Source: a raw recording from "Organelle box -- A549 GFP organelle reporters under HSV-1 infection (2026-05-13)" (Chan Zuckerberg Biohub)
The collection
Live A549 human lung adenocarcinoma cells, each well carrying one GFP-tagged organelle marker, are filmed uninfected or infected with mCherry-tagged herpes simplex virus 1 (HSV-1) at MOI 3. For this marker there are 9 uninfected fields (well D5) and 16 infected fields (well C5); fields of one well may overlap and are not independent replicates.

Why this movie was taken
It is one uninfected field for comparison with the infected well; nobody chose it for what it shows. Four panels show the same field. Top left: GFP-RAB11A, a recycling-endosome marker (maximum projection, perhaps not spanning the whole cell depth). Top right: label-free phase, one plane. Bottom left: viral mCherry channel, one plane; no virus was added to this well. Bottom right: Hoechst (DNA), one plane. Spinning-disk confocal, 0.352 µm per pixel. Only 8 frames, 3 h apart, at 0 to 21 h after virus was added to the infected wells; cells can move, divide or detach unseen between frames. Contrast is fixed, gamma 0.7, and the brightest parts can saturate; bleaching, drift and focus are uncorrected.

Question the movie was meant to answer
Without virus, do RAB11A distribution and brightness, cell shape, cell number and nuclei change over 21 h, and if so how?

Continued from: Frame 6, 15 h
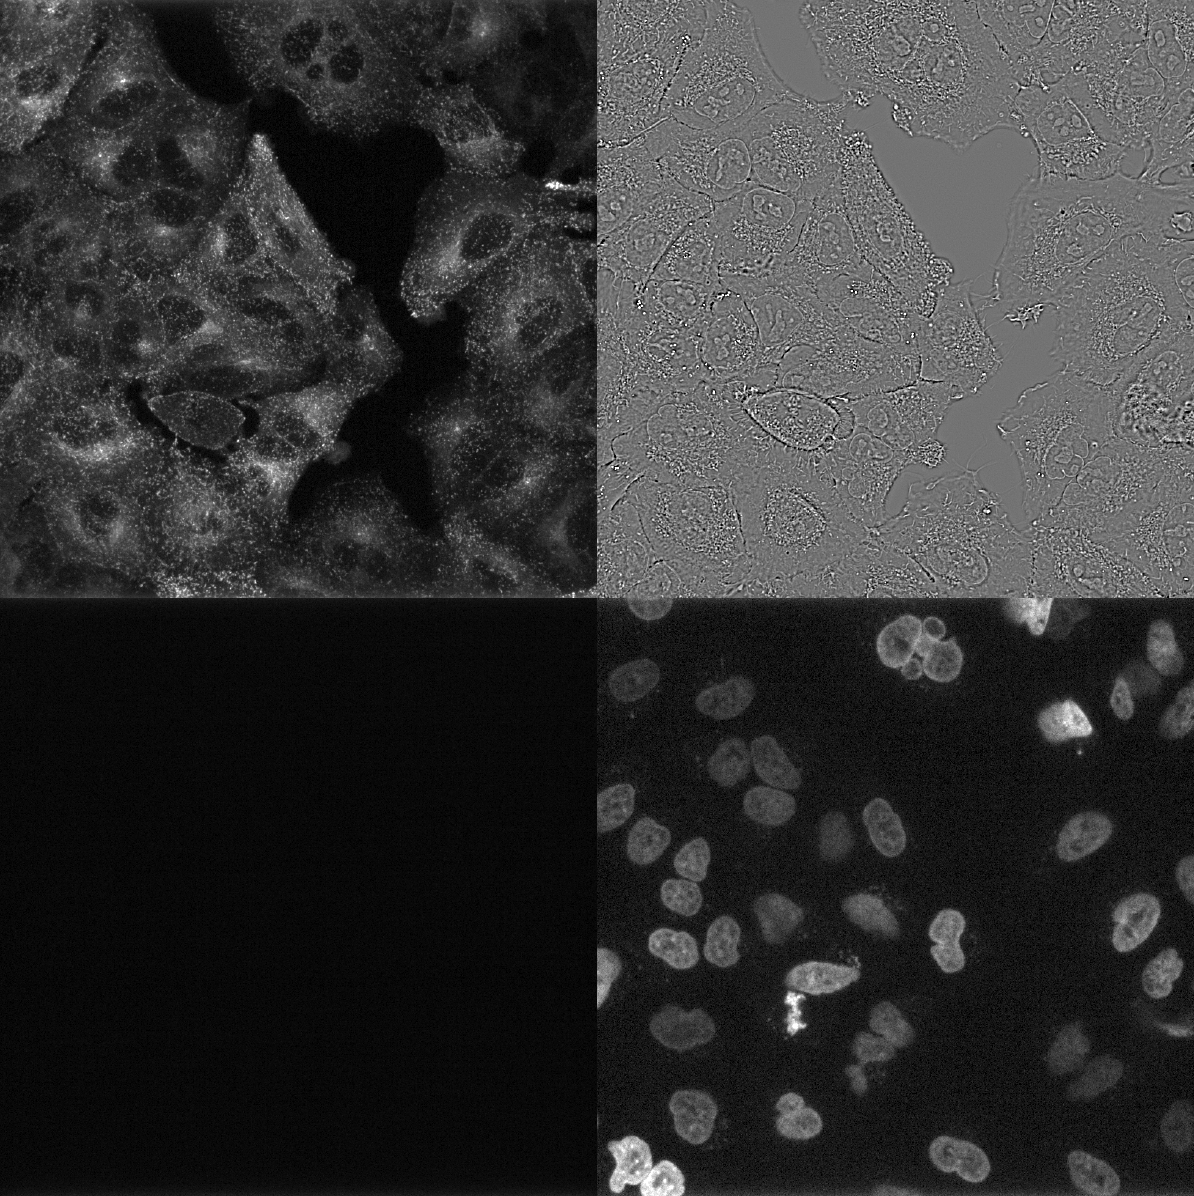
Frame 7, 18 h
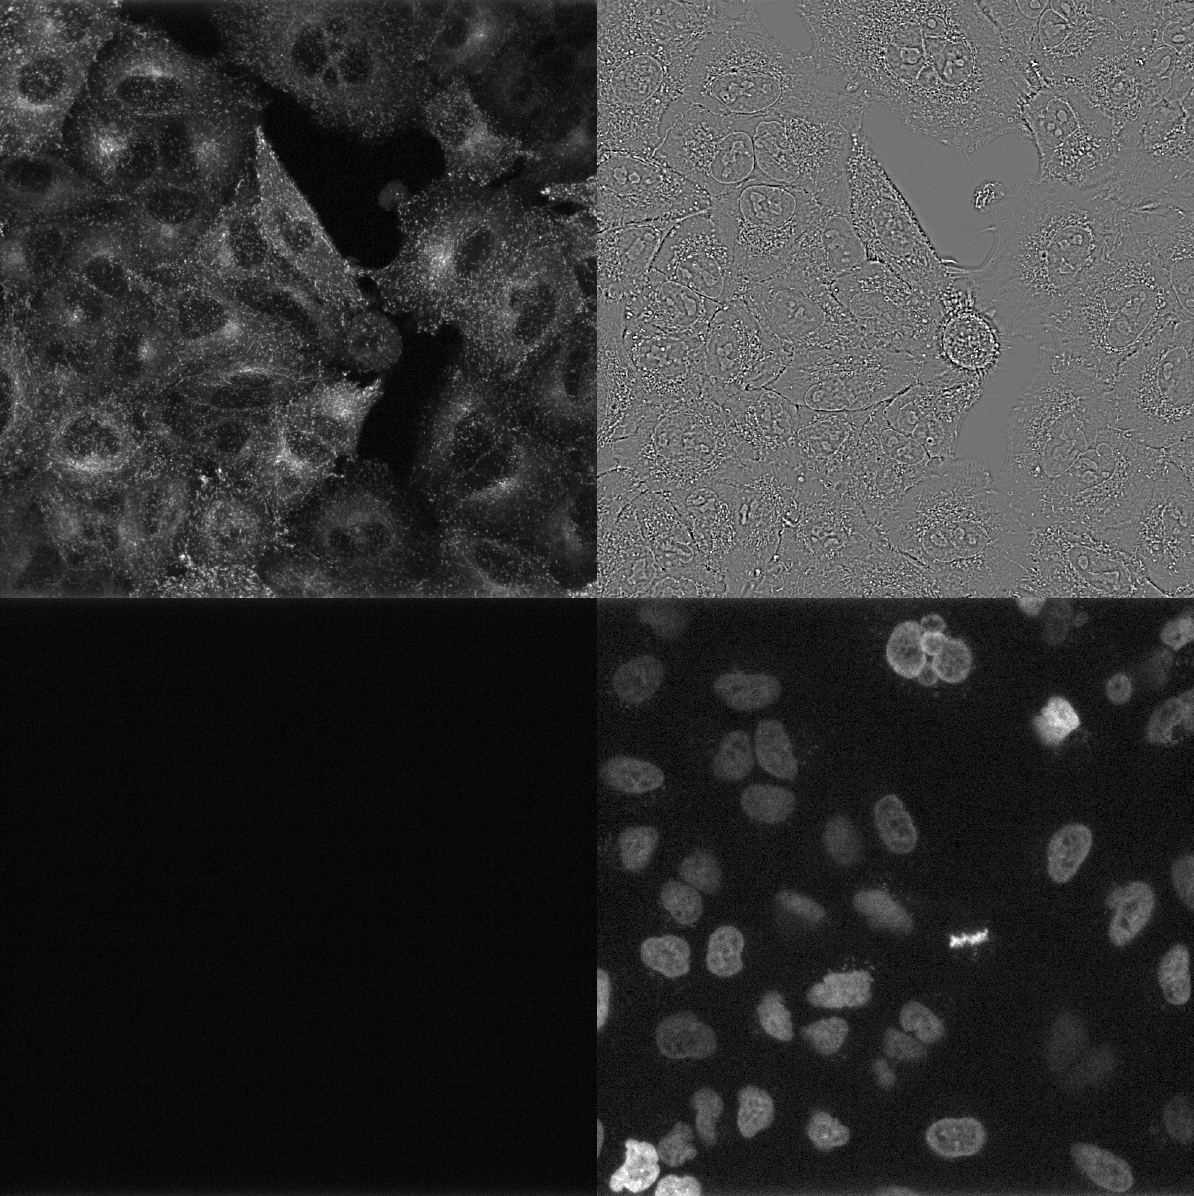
Cell division is the main event again. The cell that was in metaphase at 15 h has probably divided: two small nuclei replace its plate, and the gaps around it have closed as cells respread. A neighbour at the left island's free edge, with a deeply cleft nucleus at 15 h, has rounded up around a ragged metaphase plate, so a cleft nucleus did not prevent mitotic entry. Its bright juxtanuclear RAB11A focus has gone and its signal is dimmer, but puncta remain, as in the 15 h mitosis. At the lower left, four small nuclei lie where there were two, suggesting one or two unseen divisions.

The right island's edge cell has spread to the left island, nearly closing the gap there. Its juxtanuclear RAB11A focus, already present at 15 h, has brightened by about a third while the bright tip at its leading margin has gone, and foci have strengthened in two upper-left cells, probably through inward clustering.

The bright, angular nucleus has stayed compact without fragmenting, arguing against rapid apoptosis. The granular body at the right margin is gone, fitting loose debris or a detached dying cell. The viral channel stays empty.

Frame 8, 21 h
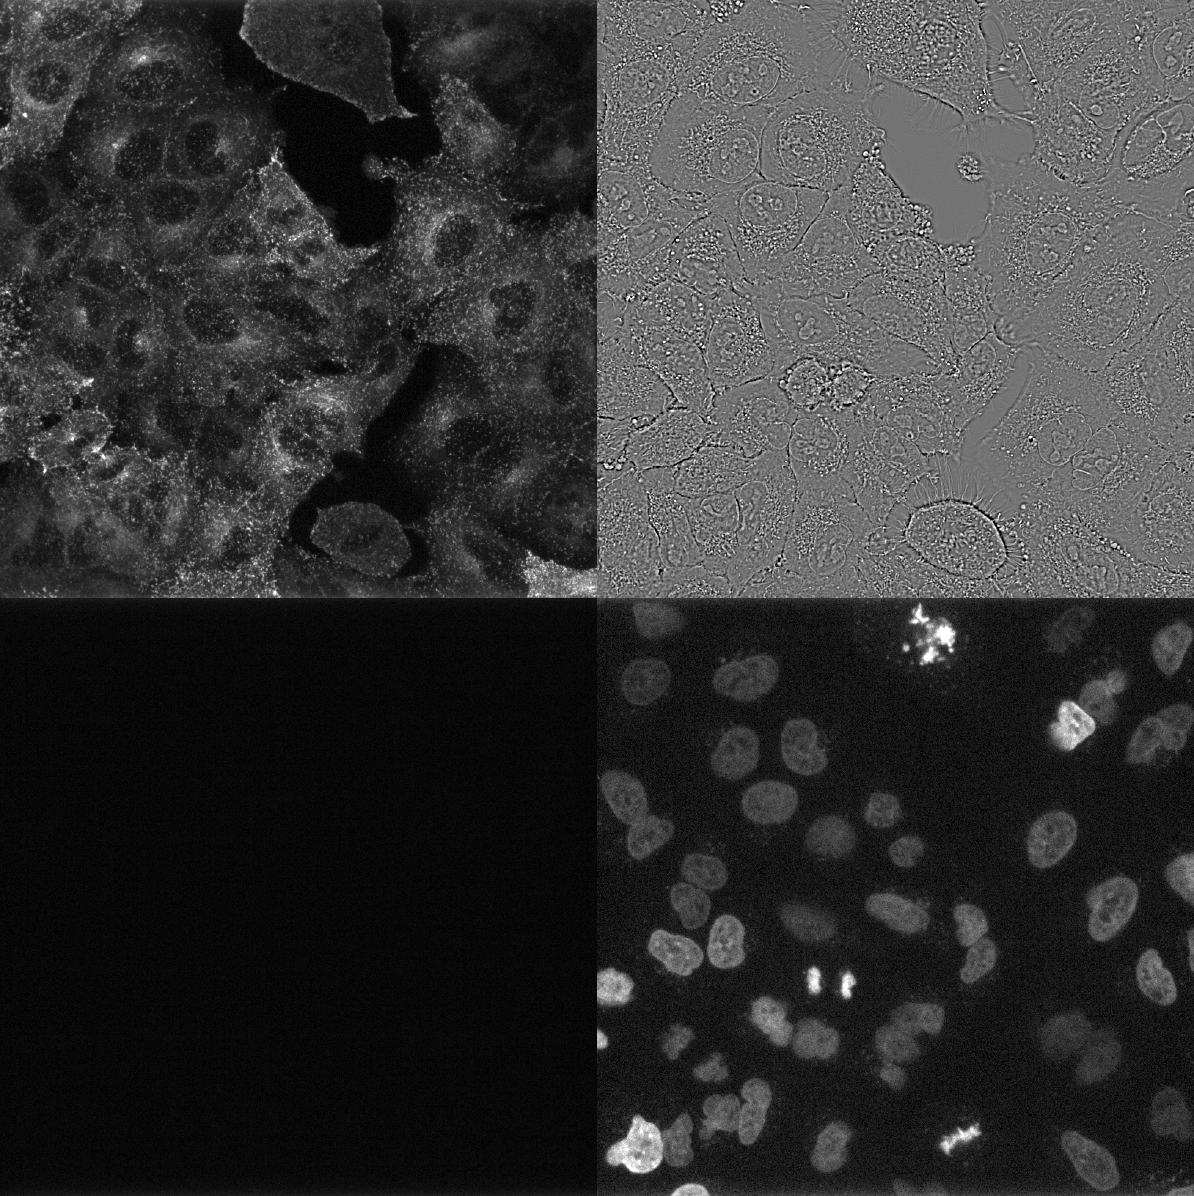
Mitosis peaks here: three cells are dividing at once, and at least three other divisions have probably finished unseen. The binucleate cell has drawn back from its neighbours, reopening substrate, and its nuclei and micronuclei have become scattered, dense clumps. Its coherent outline and retraction fibres favour disordered, perhaps multipolar prometaphase over apoptotic fragmentation, so binucleation did not prevent mitotic entry. Its RAB11A has become diffuse, with few puncta, whereas the cell below the gap, now at metaphase, keeps many small puncta.

In the left island, a large nucleus has separated into two dense plates in paired rounded cells, fitting late anaphase or telophase. The 18 h metaphase cell, the narrow edge cell and a lower-left cell have each probably given paired daughters; the lower-left pair has RAB11A-rich borders.

The right island edge cell's RAB11A focus has loosened again, showing reversible clustering. Over 21 h without virus, cells multiplied and covered most of the gaps, from about a third of the field open to less than a tenth. RAB11A redistributed mainly with mitosis and local clustering, while its signal per cell area drifted down by about 30%, possibly through bleaching. The viral channel stays empty.

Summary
RAB11A recycling endosomes return internalised membrane and adhesion proteins to the surface; other work shows that active RAB11A recruits motors to these vesicles. In these A549 cells, RAB11A marks scattered puncta with juxtanuclear foci, probably near the centrosome, over a diffuse pool. From 0 to 21 h the uninfected cells kept cycling. Mitotic cells were caught at 3, 12, 15, 18 and 21 h, and paired small nuclei suggest further unseen divisions in every interval. Dividing cells drew in, leaving RAB11A-positive retraction threads at 3 and 15 h, and neighbours later respread. The islands advanced and met between 15 and 18 h, covering most of the open substrate, although a retracting mitotic cell reopened some at 21 h. Interphase RAB11A stayed punctate, while foci gathered and loosened in single cells. The strongest cluster, at lower right at 6 h, was followed by a probable division. Mitotic cells lacked a bright juxtanuclear focus; some turned smooth and diffuse, others kept many small puncta. Recycling may support spreading, but the movie does not test this.

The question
The movie answers this partly. RAB11A showed no lasting population-wide redistribution: puncta and juxtanuclear foci are present throughout, and punctate contrast relative to mean signal stayed similar. Brightness did change: median RAB11A signal per cell area fell steadily by about 30%, and by 22–24% in two other uninfected fields of this well. Bleaching, focus or changing expression could explain this; it is a baseline that any infected-well loss must exceed. Cells spread, narrowed and became more crowded, and open substrate fell from about 30–34% of the field to 2–7%. Segmented nuclei rose from 36 to 53, through division and perhaps migration into view. Nuclei stayed mostly interphase and often lobed; their median area fell from about 240 to 190 µm², and their median Hoechst signal roughly halved, possibly from bleaching, focus or dye dilution. These fields are not independent replicates.

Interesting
1. The upper binucleate cell carried rounded DNA bodies from 0 to 18 h and showed scattered, dense chromatin clumps at 21 h. It may be entering multipolar mitosis, as binucleate human bronchial and mesothelial cells can (PMC5355243), amplifying chromosome errors. I am moderately confident; cell death remains possible. Imaging tubulin and centrosomes every few minutes, with a caspase reporter, would separate these.

2. RAB11A behaved unequally in mitosis. The binucleate cell lost more than half of its countable puncta by 21 h, but cells at metaphase at 15, 18 and 21 h kept small puncta at about their earlier density while showing no juxtanuclear focus. One 12 h mitotic cell was smooth but already dim at 9 h. Mitotic stage, expression level or cell depth may decide what is resolved; confidence is moderate with so few cells. Fast z-stacks through mitosis with a cell-cycle reporter, and transferrin-recycling assays, would help.

3. Juxtanuclear RAB11A foci strengthened and loosened within 3 h in uninfected cells, as in the right island edge cell, up by a third at 18 h and back by 21 h. The larger cluster at 6 h gave way to two nuclei with a focus each at 9 h, so it may have been a premitotic gathering. Dynein-driven clustering could shift with polarity or cell-cycle stage; confidence is moderate because focus may contribute. Fast z-stacks with a cell-cycle reporter and dynein inhibition would test this.

